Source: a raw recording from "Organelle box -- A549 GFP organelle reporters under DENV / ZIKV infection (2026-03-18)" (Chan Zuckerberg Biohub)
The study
Live A549 human lung adenocarcinoma cells, each well carrying one GFP-tagged organelle marker, were imaged in 3D every 6 h on a spinning-disk confocal, uninfected or infected with Dengue or Zika virus. The collection allows organelle appearance to be compared between conditions over time.

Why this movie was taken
It is one uninfected control field (well B3), to compare with Dengue (C3) and Zika (D3) fields carrying the same marker. Left panel: GFP-tagged VPS35, a marker for retromer/endosomes, as a maximum projection that may not span the cells' whole depth, shown with gamma 0.7; the brightest parts can saturate. Right panel: label-free phase of the same field, one plane. Scale 0.353 µm per pixel. There are only 4 frames, at 0, 6, 12 and 18 h after the first frame; two are shown black because no cells were in focus, and the record does not say which two. Filming began a few hours after virus was added to the infected wells. Cells can move, divide or detach unseen between frames. Bleaching, drift and focus are not corrected. Fields of one well may overlap and are not independent replicates. The recording was not chosen for what it shows and may be uneventful.

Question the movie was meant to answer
Without virus, how do the VPS35-GFP signal and the cells' number, shape and arrangement compare between usable frames, and does anything change?

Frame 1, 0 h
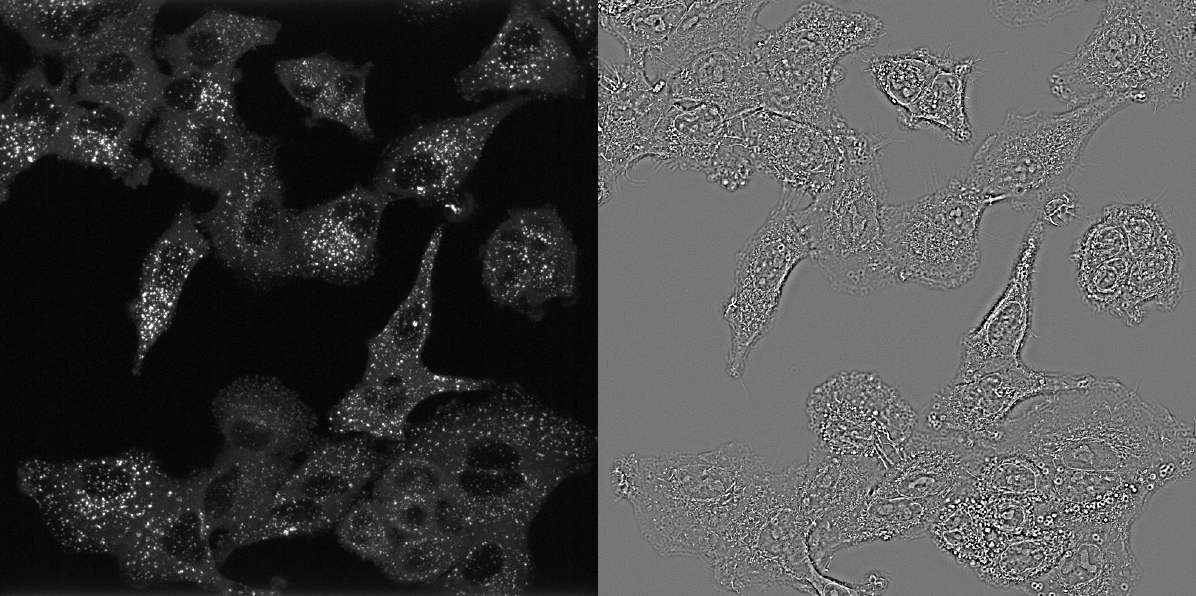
These A549 cells, an epithelial line from a lung adenocarcinoma, are sorting membrane cargo through endosomes that carry VPS35. VPS35 is the core of retromer, which works with VPS26 and VPS29. From other work, Rab7 and SNX3 help recruit retromer from the cytosol onto endosomes (PMC6031384), where it packs receptors into tubules bound for the Golgi or plasma membrane, sparing them from lysosomal breakdown. With no virus here, the field tests how much this endosome pattern and the cell layout vary on their own.

VPS35 is in both expected pools: many discrete puncta, consistent with retromer-coated endosomes, over a dim cytosolic haze, with nuclei darker. Puncta crowd beside the nucleus in several compact cells, and fill the free end of a spindle-shaped cell whose other end is still tethered to the upper island by thin fibres. In broad, flat cells they are fainter and scattered, and one cell at the edge of the lower island has only very faint ones. Such differences probably reflect expression level, cell thickness and endosome positioning along microtubules.

The culture is subconfluent: spread cells form islands separated by bare substrate, about two fifths of the field, while elongated cells and small compact groups sit in or beside the gaps, leaving room to migrate and divide. Phase shows mostly attached cells with intact-looking nuclei, and no clear mitotic figure. Granules or vacuoles crowd part of the lower island, so that feature occurs without infection.

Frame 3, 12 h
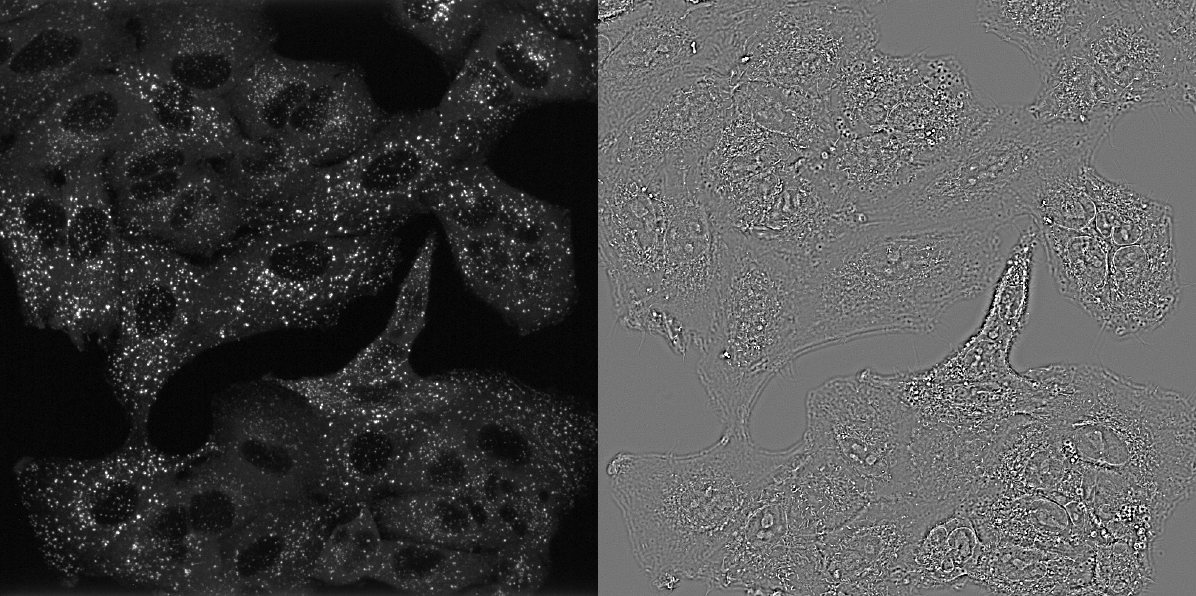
Over these 12 hours, the A549 cells spread and closed about half of the bare substrate, which fell from roughly 41% to 19% of the field, turning separate islands into a more continuous sheet. The formerly isolated small compact cells by the upper island have been incorporated, and the compact group beside it has flattened and now touches its neighbours. A tapered cell extension bridges to the lower island near where the spindle-shaped cell stood, though its identity is uncertain without the intermediate frame. Migration and spreading probably account for most of this. About 41 nuclei can be picked out against about 36 before, too small a rise to separate division from cells entering or nuclei becoming easier to see. Adjacent paired nuclei would fit division, but those in the flattened compact cells were already there at 0 h, and no clear mitosis is visible.

VPS35 remains in discrete puncta over a cytosolic haze, at an unchanged density of about 7 per 100 µm² of cell, so retromer still appears bound to endosomes. The puncta are more dispersed in many flattened cells, probably because thinner cells spread their endosomes out; some perinuclear clusters persist. Puncta over nuclei probably lie above or below them in the projection.

Vacuoles are less conspicuous in the lower island, where a cluster remains near its outer edge, but are now prominent in the upper cells that had been compact, so this feature varies without virus, although focus may contribute.

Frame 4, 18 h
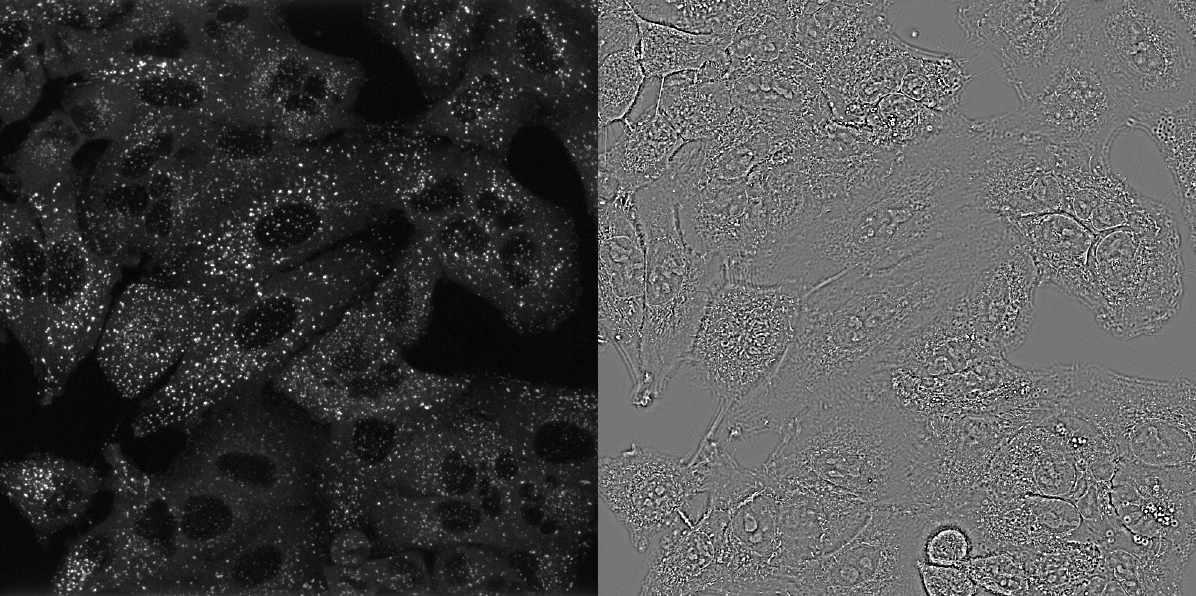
One A549 cell is now most likely in early mitosis. Near where a flat cell had stretched the bridge between the islands, a compact, granular cell has rod- and loop-like bodies at its centre, probably condensed chromosomes, and VPS35 haze is no longer kept out of its nuclear area, as expected once the nuclear envelope opens. That suggests prometaphase, though no marker reports DNA. In other cells, mitotic entry dismantles focal adhesions, so the margins draw in and leave retraction fibres (PMC9106588). If this is the bridge cell, that would explain why the bridge is gone and only thin threads span the gap. It keeps many VPS35 puncta, so retromer appears to stay on endosomes.

Around it the sheet kept remodelling, and bare substrate fell to about 12% of the field. Broad cells of the upper island advanced across the central gap and now meet the lower island, probably by lamellipodial crawling, while the tapered cell lost its point and flattened among neighbours. About 49 nuclei are visible, from division, entry or both. A rounded cell about 14 µm across in the lower island may be mitotic, dying or detaching.

Puncta stay scattered in flat cells but cluster beside the nucleus in a compact cell below the broken bridge, supporting the link to cell shape. A dim cell in the lower island stays dim, favouring stable expression differences. Vacuoles persist in the upper cells and near the lower island's outer edge, and also fill a cell at the field margin.

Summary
Retromer, built around VPS35, rescues receptors from lysosomal breakdown by packing them into tubules on endosomes. VPS35-GFP appears throughout as puncta over a cytosolic haze, consistent with exchange between cytosolic and endosome-bound pools, although exchange itself was not measured.

At 0 h the A549 cells formed separate islands, and several compact cells had puncta crowded beside the nucleus. By 12 h the cells had spread and joined into a larger sheet, and puncta were more dispersed in many flattened cells. By 18 h broad cells had crossed the central gap and the tapered cell had flattened, while the left bridge was lost. Near that bridge a compact cell had most likely entered mitosis: rod-like bodies, probably condensed chromosomes, lay at its centre and VPS35 haze filled its nuclear area. Another cell rounded up in the lower island, from division, death or detachment.

Spreading and crawling probably explain most of the closure, while division and cells entering the field may contribute. The cells changed shape and neighbours while retromer kept its punctate form, even in the probable mitotic cell, so endosome arrangement changed more visibly than retromer's membrane association.

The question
Partly answered. Without virus, VPS35-GFP stays punctate at 0, 12 and 18 h, at a steady density of about 7 puncta per 100 µm² of cell. Puncta become modestly more dispersed, chiefly between 0 and 12 h: the most crowded tenth of the cell area holds about 35% of the punctate signal at 0 h, 31% at 12 h and 32% at 18 h. Cells flatten, and bare substrate falls from about 41% to 19% to 12% of the field; two other fields of this well also filled in. Countable nuclei rise from about 36 to 41 to 49, which suggests more cells, although overlap, multinucleate cells and entry from outside prevent a division rate. Absolute brightness cannot be compared safely, given uncorrected focus and bleaching. Only the 6 h frame is black; the record's "2" probably means the second frame. One field cannot establish how this differs from Dengue or Zika.

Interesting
1. Endosome position follows cell shape: puncta cluster in compact cells and scatter in flat ones. Spreading may carry endosomes outward along microtubules, or thin cells may simply project differently. Moderately sure, but the probable mitotic cell is compact with puncta throughout, so shape is not the only control. Test with 3D distance measurements, micropatterned cells and nocodazole; infected cells that round up should be matched for shape.

2. Prominent vacuoles persist near the outer edge of the lower island at 0, 12 and 18 h, and in a formerly compact upper group at 12 and 18 h, but are sparse in most other cells. They could be lipid droplets, macropinosomes or swollen endolysosomes. Fairly sure they vary between cells without virus, unsure of their identity. Test with a lipid dye, fluid-phase dextran and LAMP1, following single cells every few minutes.

3. The cell bridging the left gap at 12 h may be the one in mitosis at 18 h, so mitotic retraction could have broken the bridge and left the thin threads. Fairly sure of the mitosis, less sure that it is the same cell or that it broke the bridge; pulling by crawling neighbours is an alternative. Test with a chromatin marker and an adhesion marker filmed every few minutes, asking whether bridges break at mitotic entry.

